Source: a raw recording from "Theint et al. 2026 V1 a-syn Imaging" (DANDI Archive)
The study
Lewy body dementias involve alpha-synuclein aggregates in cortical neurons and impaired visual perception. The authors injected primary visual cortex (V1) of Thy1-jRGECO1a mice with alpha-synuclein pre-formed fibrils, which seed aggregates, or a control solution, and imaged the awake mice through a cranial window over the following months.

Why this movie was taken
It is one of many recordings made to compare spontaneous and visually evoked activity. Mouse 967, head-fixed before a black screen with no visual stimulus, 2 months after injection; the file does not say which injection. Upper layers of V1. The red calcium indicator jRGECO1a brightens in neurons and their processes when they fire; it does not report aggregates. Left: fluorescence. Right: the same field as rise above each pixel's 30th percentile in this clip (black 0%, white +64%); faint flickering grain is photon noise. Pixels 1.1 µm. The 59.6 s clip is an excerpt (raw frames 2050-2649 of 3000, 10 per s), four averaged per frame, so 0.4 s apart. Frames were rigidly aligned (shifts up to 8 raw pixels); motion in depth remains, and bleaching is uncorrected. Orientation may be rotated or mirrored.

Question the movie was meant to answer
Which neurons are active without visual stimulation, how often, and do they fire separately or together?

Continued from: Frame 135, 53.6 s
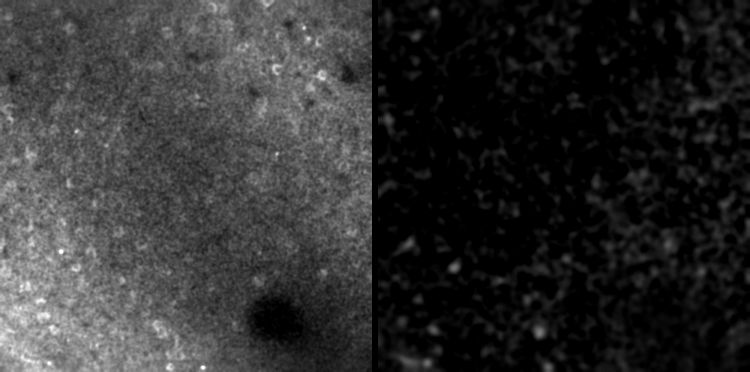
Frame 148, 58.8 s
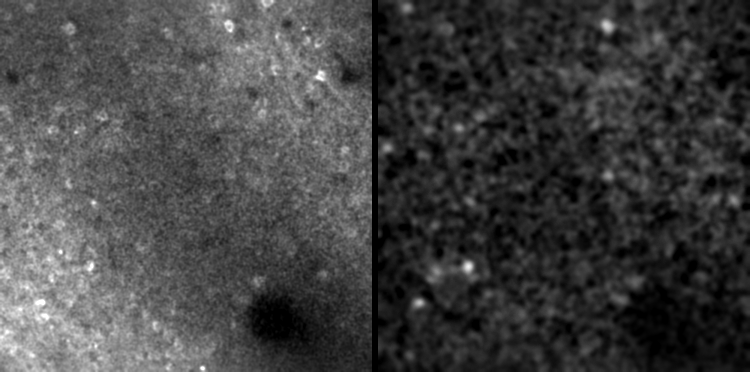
The cortex again goes from a few cells firing in near silence to a broad active phase. At 54.4 s several scattered somata are raised while the neuropil stays low. The best evidence is one already ring-shaped and weakly raised at 53.6 s, and another beyond the large vessel that was faintly outlined, then brightens and is back at baseline by 55.2 s. A lone strong soma at 56.0 s, at the site of the neuron prominent at 11.6 and 14.4 s, appears in both views together, so it may have fired or entered the plane.

After a brief neuropil rise at 56.4 s and renewed quiet, the glow climbs from 57.6 s and is clear across the field now, probably from shared input or arousal. One neuron away from the vessels rises from 58.0 s to a peak at 58.4 s, when another toward the large vessel is equally bright, and is fading now; a neighbour, raised at 55.2 s and an almost unraised ring at 58.0 s, is raised again. The bright edge soma on the far-vessel side was a faint ring for several frames before it brightened, so firing is plausible there too.

Overall, firing looks sparse and mostly separate, with changing partners in most shared phases; synchrony remains unproven.

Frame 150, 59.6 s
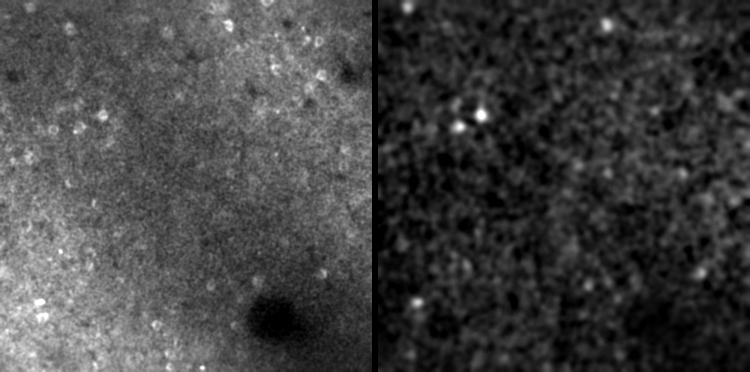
The broad rise dips for 0.4 s, and two neighbouring neurons then light up together as the neuropil recovers. The neuropil roughly halves at 59.2 s, without reaching silence, and is back now to about 9% above baseline. With an indicator whose signal halves in under 0.2 s in such mice (PMC6181368), a short pause in shared input could do this, and steady bright puncta keep their brightness through both steps. Some cell outlines change, so a little depth motion may still contribute.

The two neighbours, on the side away from the far vessel, were weakly raised at 59.2 s and are strong now. Their gradual rise favours overlapping spike bursts, but their rings also sharpened, so local co-activity is only suggested. The soma near the edge on the far-vessel side dims at 59.2 s and then returns, keeping its ring throughout, which suits two separate bursts. A lone edge cell peaks at 59.2 s and vanishes from both views.

One neuron away from the vessels stays raised throughout while the neuropil fluctuates, making sustained firing plausible. The clip ends with sparse, mostly separate activity, occasional local pairings and no demonstrated synchrony.

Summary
In this patch of upper V1, probably mostly excitatory neurons spike on recurrent input and brain state while the screen stays black. Calcium entry brightens jRGECO1a, whose signal in such mice halves in under 0.2 s (PMC6181368), so cells bright for several frames were probably still firing. The cortex alternated between near silence (deepest at 6.8-7.6 s, also 13.2, 22.4, 31.2 and 37.6 s) and active phases when the neuropil glow rose broadly and a changing minority of somata lit up. The largest peaked 14-20% above baseline at 4.0, 5.2, 40.8, 42.4, 50.4 and 52.4 s; smaller ones came at 26.0, 32.0, 36.8 and 58.8 s. Some neurons instead fired in quiet tissue: one burst at 6.0 s, faded, and fired again for over a second from 8.0 s. Others probably burst at 34.0, 39.6, 41.2 and 44.4-45.2 s. Shared input or arousal probably drives the phases. The plane also shifted in depth around several large ones, exaggerating some rises and turnover of cells.

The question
Partly answered. Without visual stimulation, scattered somata on both sides of the field are active, mostly in separate brief bursts. The best evidence is the burst at 6.0-6.4 s, the cell beside the large vessel at 39.6-40.4 s, a ring-shaped soma on the far-vessel side that brightens at 32.4, 34.0 and 36.8 s, and two far-vessel neighbours peaking in turn at 40.8 and 41.2 s. Some cells brighten together: four at 0.8 s in quiet tissue, an adjacent pair at 14.4-15.2, 16.4 and 17.2 s, and two distant somata at 44.4-45.2 and again at 51.2-52.0 s. Partners usually change and many outlines appear only with the signal, so wider synchrony is not shown. Rates cannot be given: cells leave the plane or fade into the neuropil at rest, 0.4 s frames miss single spikes, and one minute is short. Nothing here links firing to alpha-synuclein, as the injection is unknown.

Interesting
1. Steady bright puncta, which should not follow calcium, dim at 2.0, 4.8, 40.4 and 52.0-52.4 s, close to the largest active phases, but hold their brightness in the silence at 6.8-7.6 s and in the sudden fall at 37.2 s. So movement accompanies some phases without explaining every neuropil swing. Arousal could raise activity and move the brain together. The timing is fairly sure, its cause not. Test: record running and pupil size, and track depth with a calcium-insensitive marker.

2. Two pairs recur: close neighbours (14.4-17.2 s) and cells half a field apart (44.4-45.2, 51.2-52.0 s). Their signals correlate at 0.5-0.6 over the clip, above every time-shifted comparison, but the pairs were picked after seeing them. They may share input; a returning plane could also reveal both. Low to moderate confidence. Test: fast volumetric imaging of all pairs against shuffled data, then paired recordings.

3. One tiny bright spot away from the vessels keeps its place from 0.0 to 59.6 s with no clear rise, yet almost disappears at 2.0, 4.8 and 52.0-52.4 s and returns. A compact lysosomal or autofluorescent deposit fits that better than a dendrite running through depth, which a shift would not hide. Position is fairly sure, identity a guess. Test: a z-stack, emission spectra and lysosomal staining.

